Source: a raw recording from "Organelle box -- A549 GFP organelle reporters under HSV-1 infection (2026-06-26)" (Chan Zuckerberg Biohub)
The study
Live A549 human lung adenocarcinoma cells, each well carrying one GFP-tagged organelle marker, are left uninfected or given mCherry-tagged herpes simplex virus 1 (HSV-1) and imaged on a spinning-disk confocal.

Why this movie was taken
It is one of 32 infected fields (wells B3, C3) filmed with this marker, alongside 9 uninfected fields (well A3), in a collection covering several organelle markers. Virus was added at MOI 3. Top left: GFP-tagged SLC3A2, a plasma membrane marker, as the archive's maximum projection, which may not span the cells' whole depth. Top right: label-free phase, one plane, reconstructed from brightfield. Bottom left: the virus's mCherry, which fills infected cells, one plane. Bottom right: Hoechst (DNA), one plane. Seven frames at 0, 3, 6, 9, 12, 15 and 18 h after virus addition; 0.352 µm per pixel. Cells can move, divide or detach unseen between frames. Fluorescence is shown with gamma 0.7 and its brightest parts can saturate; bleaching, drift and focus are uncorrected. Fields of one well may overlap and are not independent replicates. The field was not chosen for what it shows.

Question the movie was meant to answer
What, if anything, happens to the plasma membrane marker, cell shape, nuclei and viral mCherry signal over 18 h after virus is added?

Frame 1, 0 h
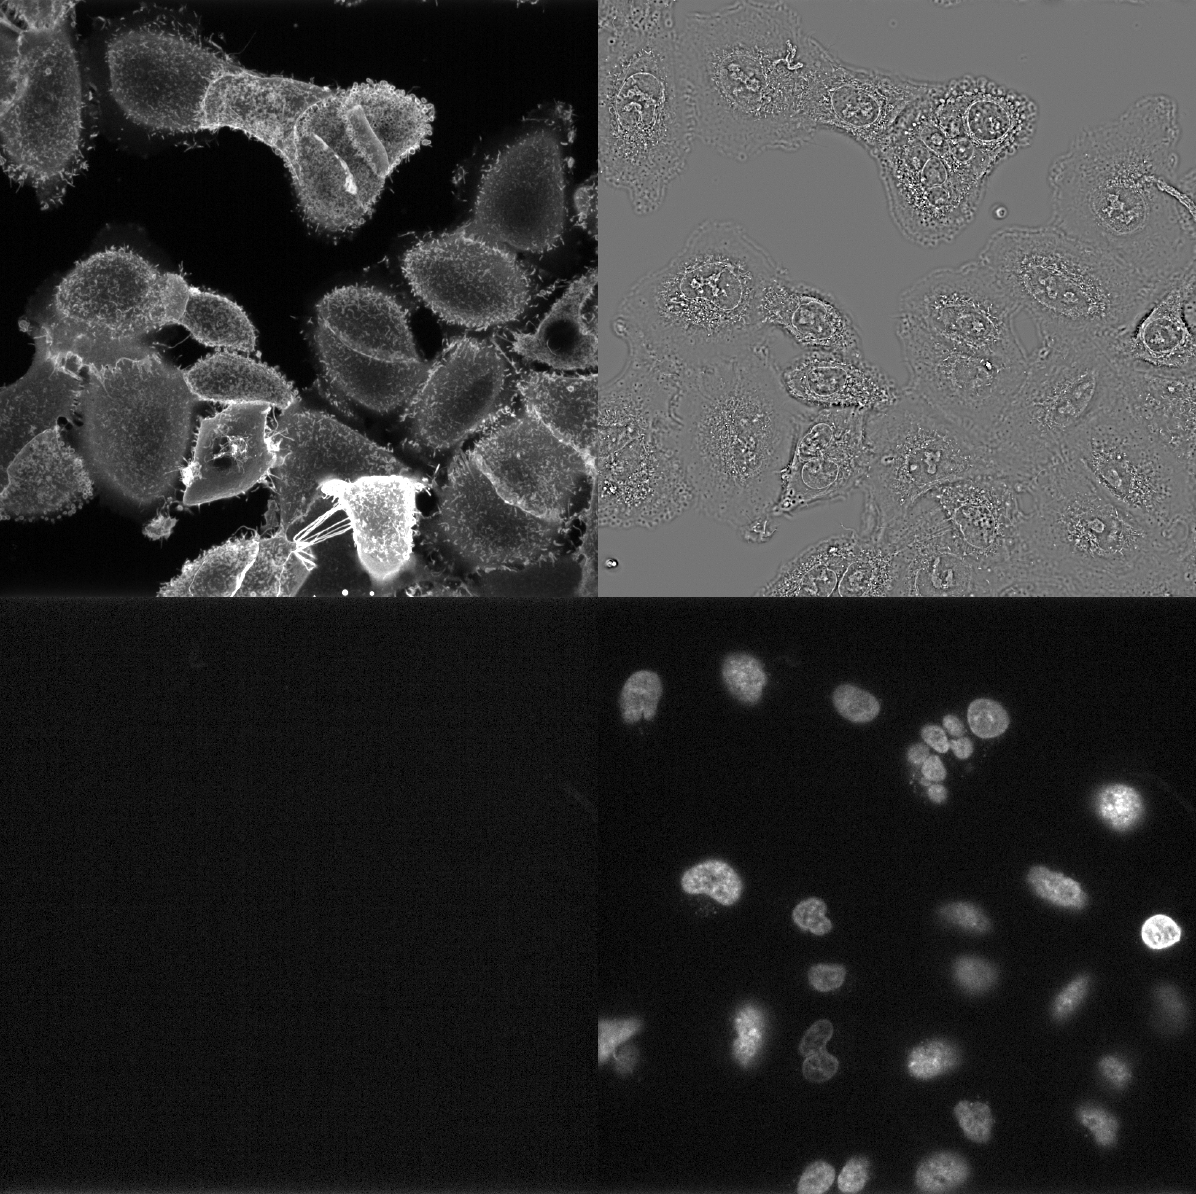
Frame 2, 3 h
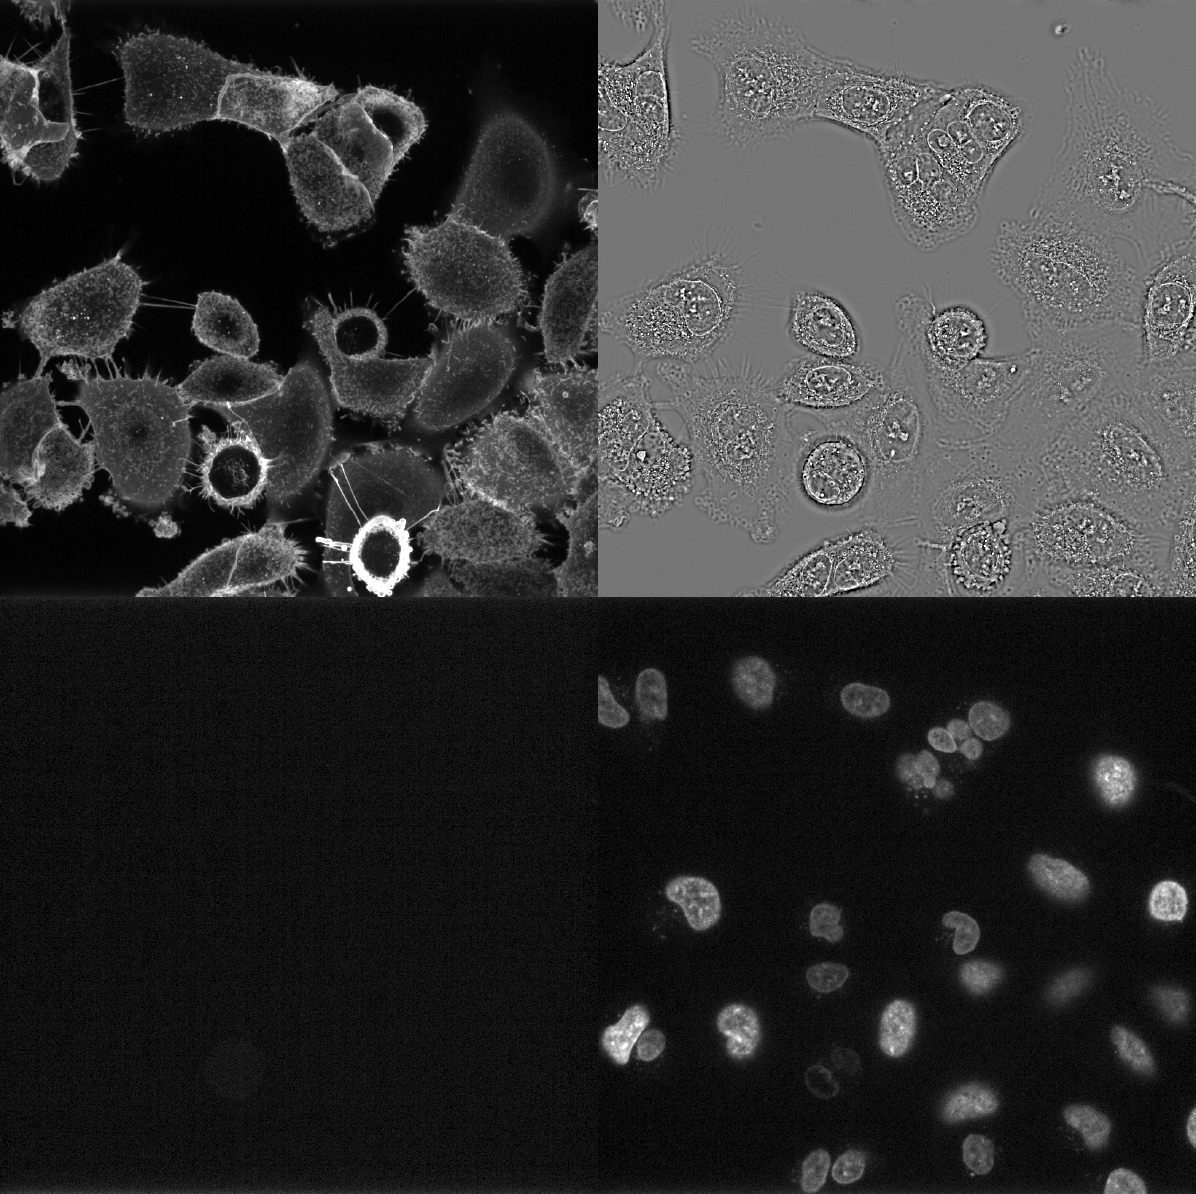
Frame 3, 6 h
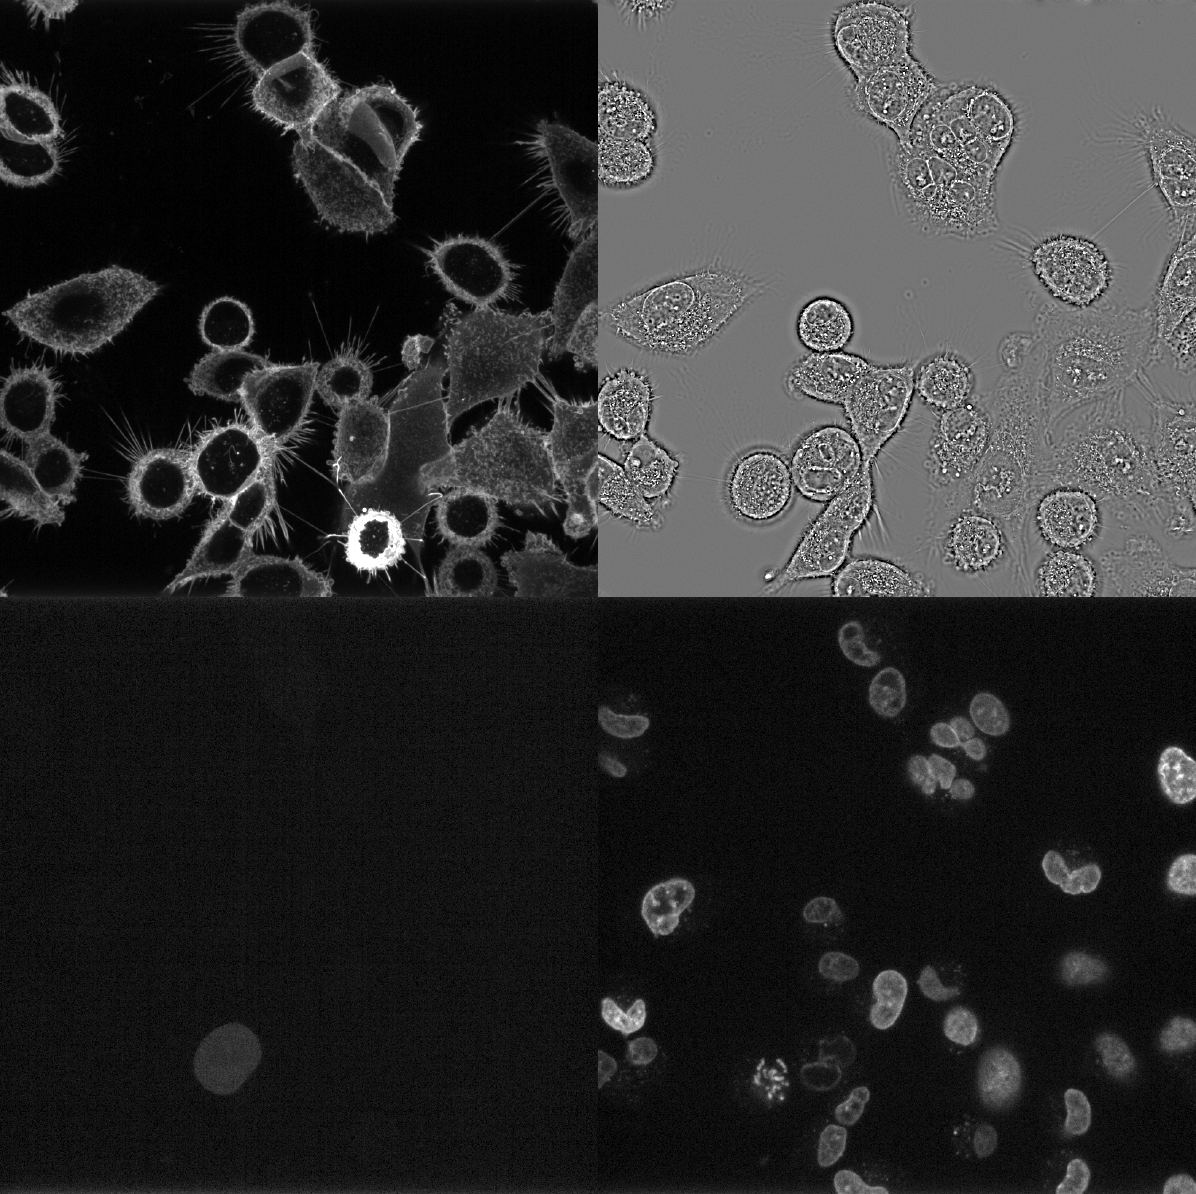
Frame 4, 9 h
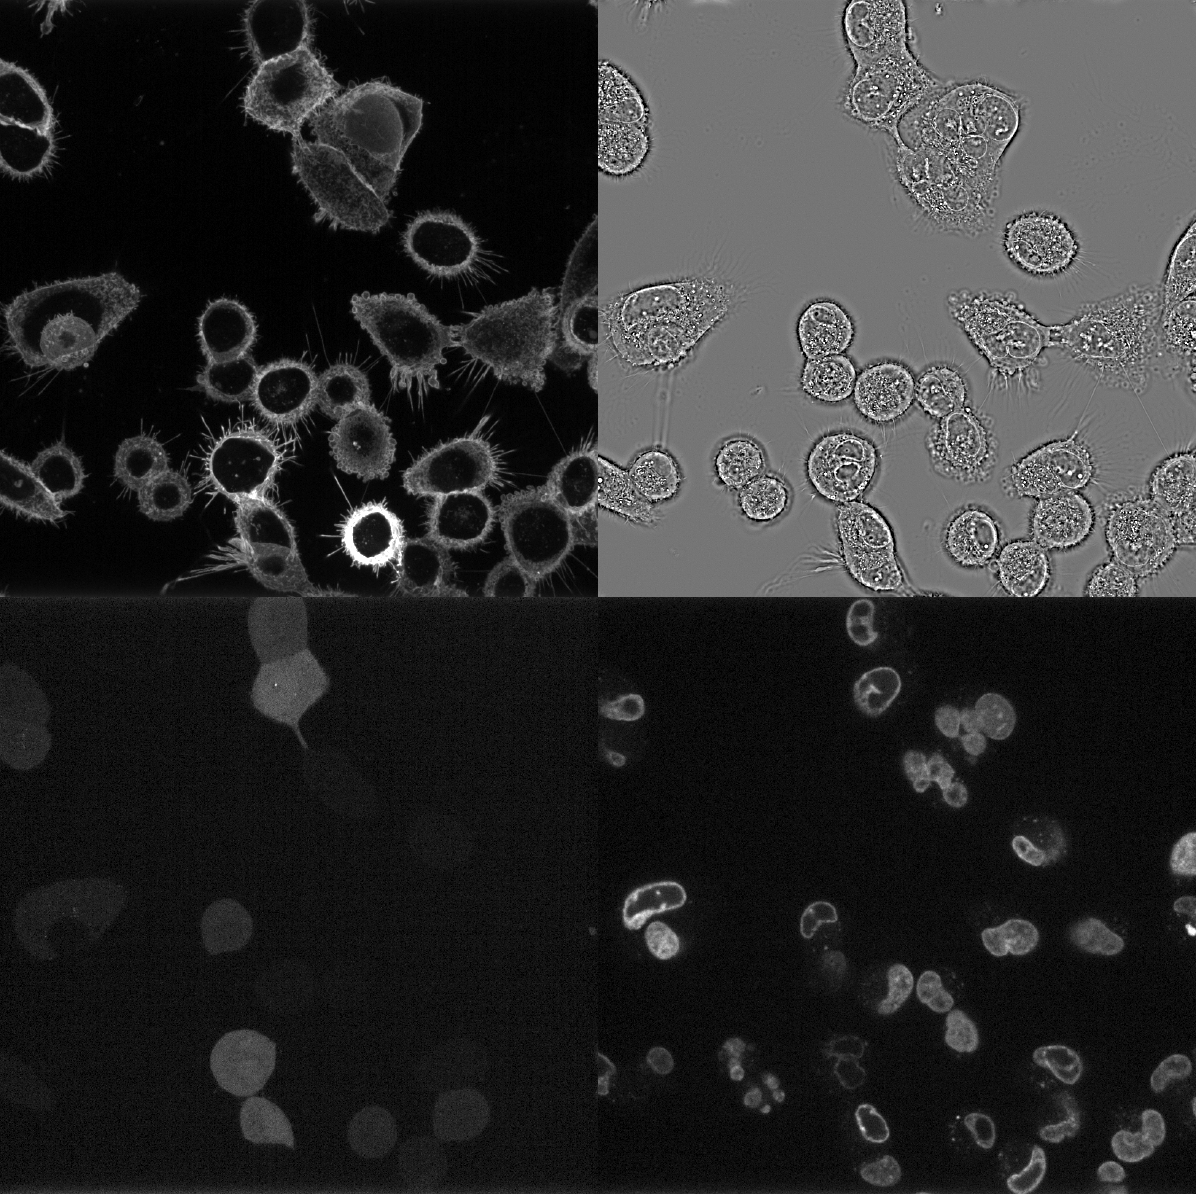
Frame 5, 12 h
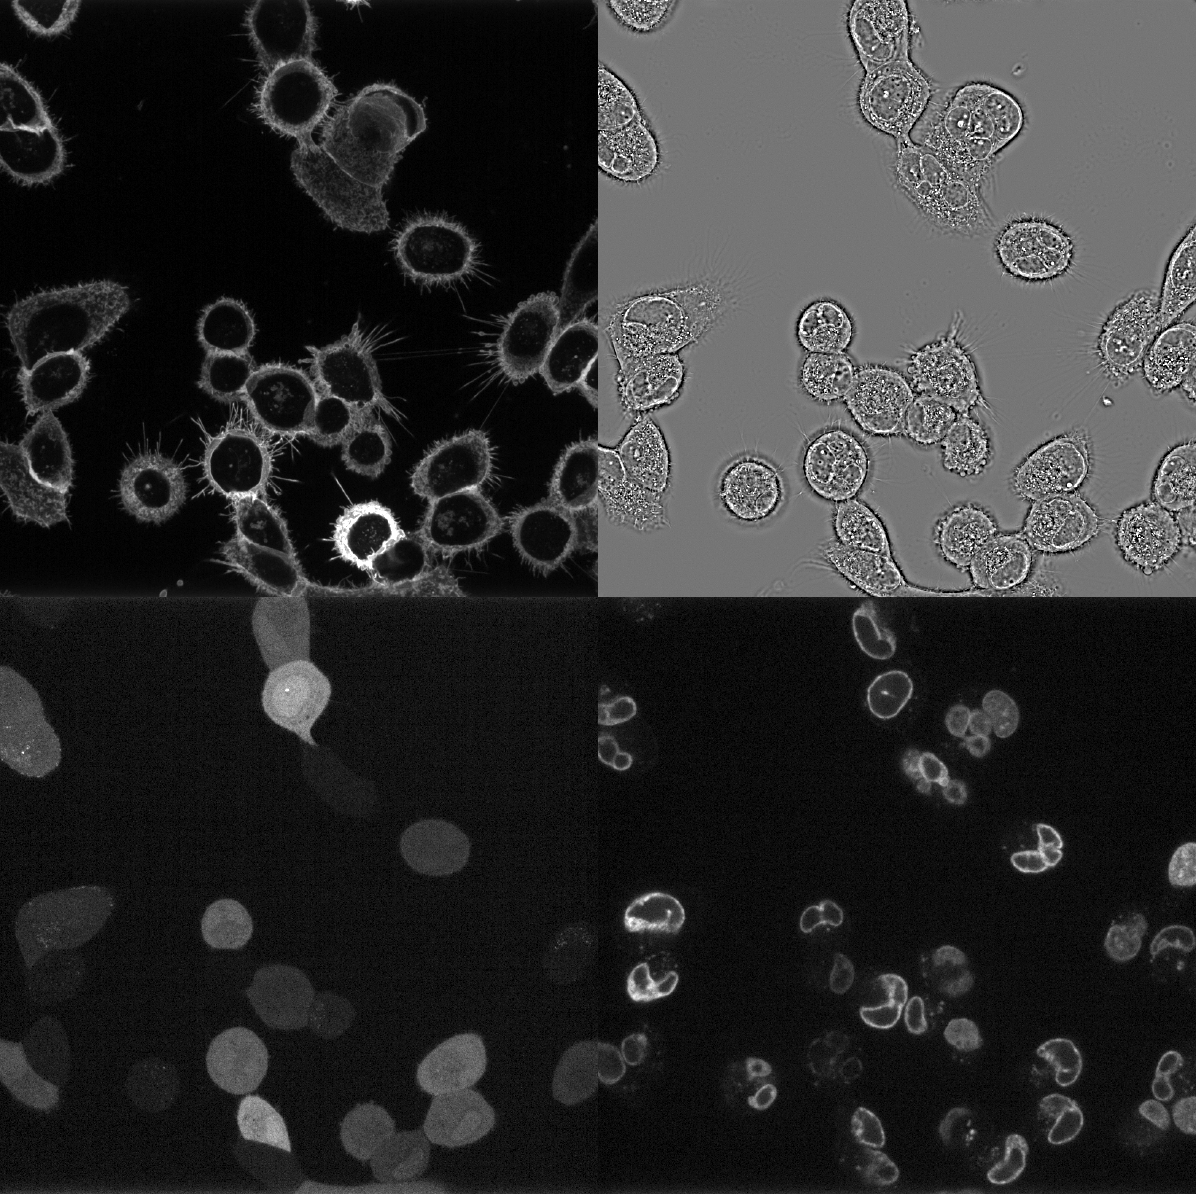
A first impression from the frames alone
Cell rounding runs hours ahead of detectable viral reporter. Seen: two of three cells rounded at 3 h lack mCherry, and many rounded cells at 6 h are still at background; several become positive at 9 h. Established: fluorescent protein maturation and promoter timing delay reporter detection, and HSV-1 alters adhesion and cytoskeleton. Inference: detachment could begin with entry, tegument or immediate-early proteins, or come from the inoculum itself. The field cannot separate these.

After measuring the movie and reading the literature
Many cells round up before virus reporter shows
In wells given herpes simplex virus, many lung cells shrank and rounded up while the virus's red reporter was still invisible in them (32 of 44 rounded nuclei at 6 hours); a slow reporter in already infected cells is the likeliest reason, but the cause was not tested.

The tests that would decide the cause could not be run: no mock-inoculated well, inactivated virus, inhibitor or viral protein stain exists with this marker. The one predictive test available came out negative: dark rounded cells were not clearly likelier than dark flat ones to turn reporter-positive by the next frame (13/23 v 10/24 from 6 h, p=0.39; 1/5 v 16/56 from 3 h; 3/7 v 6/8 from 9 h).

What is seen holds up. At 3 h three cells in this field are rounded; one has weak mCherry, one is borderline and the bright SLC3A2 cell is at background. At 6 h six hand-placed rounded cells are at background while a rounded neighbour reads z=69. Of six position-matched cells positive at 9 h, four were at background at 6 h; five other rounded cells were still dark. At least one dark round cell at 6 h is probably mitotic.

All four infected movies opened, from two wells, show the pattern; two uninfected movies from one well do not. Pooled, 32 of 44 rounded nuclei were dark at 6 h and 7 of 52 at 12 h. The membrane footprint is half lost at 4.8-6.0 h; the positive fraction is half risen at 6.4-8.6 h. So the population lead is about 1-4 h at 3-h sampling. It is not a rule for each cell: rounding came first in 14 linked tracks, in the same frame in 11 and after the reporter in 6, with 57 tracks too short. At 18 h 17 of 70 nuclei were positive without being scored round.

The likeliest reason is that dark cells are infected and the reporter shows late. At 18 h 66 of 70 nuclei are positive. At 6 h dark nuclei have brighter rims than controls: 1.02 rounded and 0.82 flat v 0.42. Chromatin moves to the rim as viral compartments enlarge, from about 4 h in Vero cells (PMC6832731). But this proxy is imperfect: the difference holds in the sharpest nuclei (1.02 and 0.91 v 0.66) and vanishes in duller ones, so viral activity in dark cells is inferred.

Entry, tegument, immediate-early products and inoculum all remain possible for the earliest change, because phase texture rises by 3 h in reporter-negative cells of all four infected fields.

The projection could bias the GFP footprint, but compact outlines also appear in single-plane phase and control footprints grow.

No paper accompanies the data. Rounding is classical HSV-1 damage (PMC10317221); the nearest opened study saw it from 8-10 h in HeLa with a GFP virus (PMC6249643). What remains is a practical caution: reporter-negative need not mean unaffected.

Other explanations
Inoculum or medium effect without infection: about 15% as the main cause. For: phase texture at 3 h is raised in reporter-negative nuclei of all 4 infected fields (1161-1410 v 652 and 680 in 2 controls), and dark rounded cells were not clearly likelier to light up next. The control is not stated to be mock-inoculated. Against: effect grows to 9 h and 66 of 70 nuclei end positive; but nearly universal positivity cannot itself separate cause, as all cells received both inoculum and virus. Untested.
Incoming virion or tegument effect without new gene expression: about 15% for the earliest change (overlaps with the best explanation). Untested; needs inactivated virus or inhibitors.
Well or position effect: one uninfected well only, so a well difference unrelated to virus is not formally excluded; two infected wells agree, making it unlikely (<5%).
Mitotic rounding: explains at least one dark round cell at 6 h and control round cells; the remaining 6 h cells were not all scored for mitosis.
Detection or focal plane: a plane artefact is unlikely for absence in rounded cells, since the plane cuts their nuclei and reads z 69 in a rounded neighbour. Reporter sensitivity does set the length of the lead.
Phototoxicity alone: two uninfected fields in the same experiment stay spread; virus plus light not tested.

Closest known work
Nearest, opened by keyword passages: PMC6249643, HSV-1-GFP (CMV promoter, MOI 10) in HeLa by holotomography, CPE from 8-10 h, HSV sampled at 0 and 8-16 h. Same: label-free shape change with a reporter virus. Differs: cell line, MOI, no early sampling, no rounding-to-reporter interval in the passages read. What is left as new: a population-level lead of about 1-4 h in A549, at 3-h resolution.
PMC6832731 (opened, passages): EYFP-ICP4 live imaging, enlarged compartments about 4 h with chromatin marginalisation in Vero. Supports the rim reading; no rounding in passages read.
PMC10317221 (opened, passages): rounding is classical HSV-1 CPE; a VP22-deleted virus with late translational shutoff replicates in fibroblasts without it. Differs: cell type, no early order; it suggests late protein synthesis matters there, which does not favour an entry-only cause.
PMC7326776 (opened, passages): single-cell ICP4-YFP timing; no rounding found.
Abstract only: PMC10385634 (ICP4, Rap1b), PMC5686157 (mouse cytomegalovirus M25 rounding), both a check.
Opened, not relevant to timing: PMC12455958, PMC11496782, PMC5051704.

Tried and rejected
First nucleus script failed on saving, rerun as a check. Plain background subtraction was affected by stripes: it called 8% of nuclei positive at 0 h in B3_10, against 0 of 94 in the four fields after destriping; the B3_10 half-time in a check uses the earlier, uncorrected fractions, and all reporter half-times use them. Sharpness correlates with rim/core in controls (rho 0.45) and the rim difference is confined to the sharpest bin. Dark rounded cells predicting the reporter: not supported. Per-cell order by nearest-neighbour links, not checked by eye: underpowered, 57 short tracks.
Processing: GFP is a maximum projection that may miss part of the cell depth, so the dark GFP centre and footprint could change with cell height, dimming or a fixed threshold; the outlines are also compact in the single-plane phase image, and control footprints grow rather than shrink, so projection does not create the rounding. Phase texture depends on focus. Gamma 0.7 alters intensity ratios; I inverted it approximately for rim/core. The mCherry floor is about grey 17, not clipped. Three-hour sampling limits lead times. Rounding thresholds were chosen after viewing the movies.

